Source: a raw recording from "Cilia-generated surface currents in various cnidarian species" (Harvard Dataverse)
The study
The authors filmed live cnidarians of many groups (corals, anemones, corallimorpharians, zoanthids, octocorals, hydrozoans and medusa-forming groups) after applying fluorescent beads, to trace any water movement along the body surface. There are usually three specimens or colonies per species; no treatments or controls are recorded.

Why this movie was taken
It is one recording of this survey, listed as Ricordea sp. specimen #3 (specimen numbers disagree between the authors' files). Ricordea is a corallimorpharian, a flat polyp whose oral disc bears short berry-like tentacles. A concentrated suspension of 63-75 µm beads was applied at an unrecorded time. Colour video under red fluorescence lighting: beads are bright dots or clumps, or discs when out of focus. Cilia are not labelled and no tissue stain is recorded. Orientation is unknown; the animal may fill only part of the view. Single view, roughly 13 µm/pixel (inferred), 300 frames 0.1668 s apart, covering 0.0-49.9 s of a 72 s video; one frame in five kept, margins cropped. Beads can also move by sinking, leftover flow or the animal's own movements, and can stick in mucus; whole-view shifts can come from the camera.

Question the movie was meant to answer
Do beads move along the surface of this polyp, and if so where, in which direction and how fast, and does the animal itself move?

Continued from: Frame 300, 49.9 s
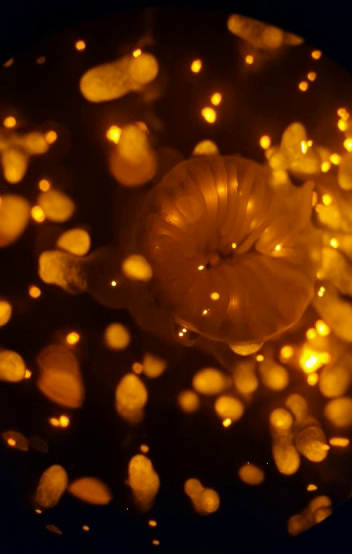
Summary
The Ricordea polyp recirculates water and beads over its raised mouth cone, probably with epidermal cilia, beneath a slower overlying current. From 0 to 13 s, beads climb the ribs from the lower margin and flanks at about 0.3-0.7 mm/s, then slow near the slit; some round the lips and leave. From 14 to 23 s this supply becomes intermittent, while beads emerge at the slit and retreat over the lower ribs at 0.05-0.2 mm/s, at or below drift speed (0.15-0.2 mm/s). Around 25-27 s several turn and return against the drift. From 29 s outward release dominates again and some beads cross the rim into the tentacles, but others keep looping back until the end. Individual beads complete circuits from slit to lower ribs and back in about 12-13 s: slow, soft and probably high on the way out, fast, sharp and close to the tissue on the way in. Many also slip into furrows or under the lips, where the tissue glows around them, and beads later come out at the slit. The cone carries far fewer beads by 49.9 s than at 0 s. No swallowing is established, and no contraction drives the transport.

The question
Answered for beads, less so for cause. Beads move along the cone inward from the lower margin and both flanks, typically at 0.3-0.5 mm/s with peaks near 0.7 mm/s, and outward mainly over the lower ribs at 0.05-0.2 mm/s, with one exit near 0.6 mm/s. Speeds rest on an inferred scale, which the bead size supports. Inward paths against the drift (2-13, 23-27 and 42-50 s) best show surface transport; steady outward paths to the tentacles could be drift. Many beads on tentacles and ribs stay put. The animal hardly moves: even changes of 1-2% in image scale (0-7 s and 38-42 s) look like refocusing, though a pale fold becomes more visible inside the mouth from about 15 s, so slow lip movement is possible. Cilia are unseen, and no control separates their flow from residual current.

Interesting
First, one bead in a furrow of the far ribs surfaces, moves about 0.1 mm toward the mouth, sinks and returns every 3.2 s throughout, and another on the opposite flank brightens every 4-5 s. With the larger loops, this points to standing eddies at two scales. I am confident of the repetition, fairly confident of ciliary vortices, which occur in other hexacorals [PMC7200650, PMC13319206]. Depth-resolved tracking with live and cilia-arrested polyps would test it.

Second, beads disappear under lit-up folds and appear at the slit as half-hidden slivers at least a dozen times. Passage under the lips is likely; ejection from the pharynx, seen in black corals [PMC13319206], is possible but unproven. Side-view imaging with individually distinguishable beads would tell.

Third, the cone loses most beads while many on tentacles stay, and two rest in one spot at the lower rim from about 31 s. The cone may clear itself while tentacles and rim retain particles in mucus. The contrast is fairly clear, but the mechanism is not. Mucus staining would test it.

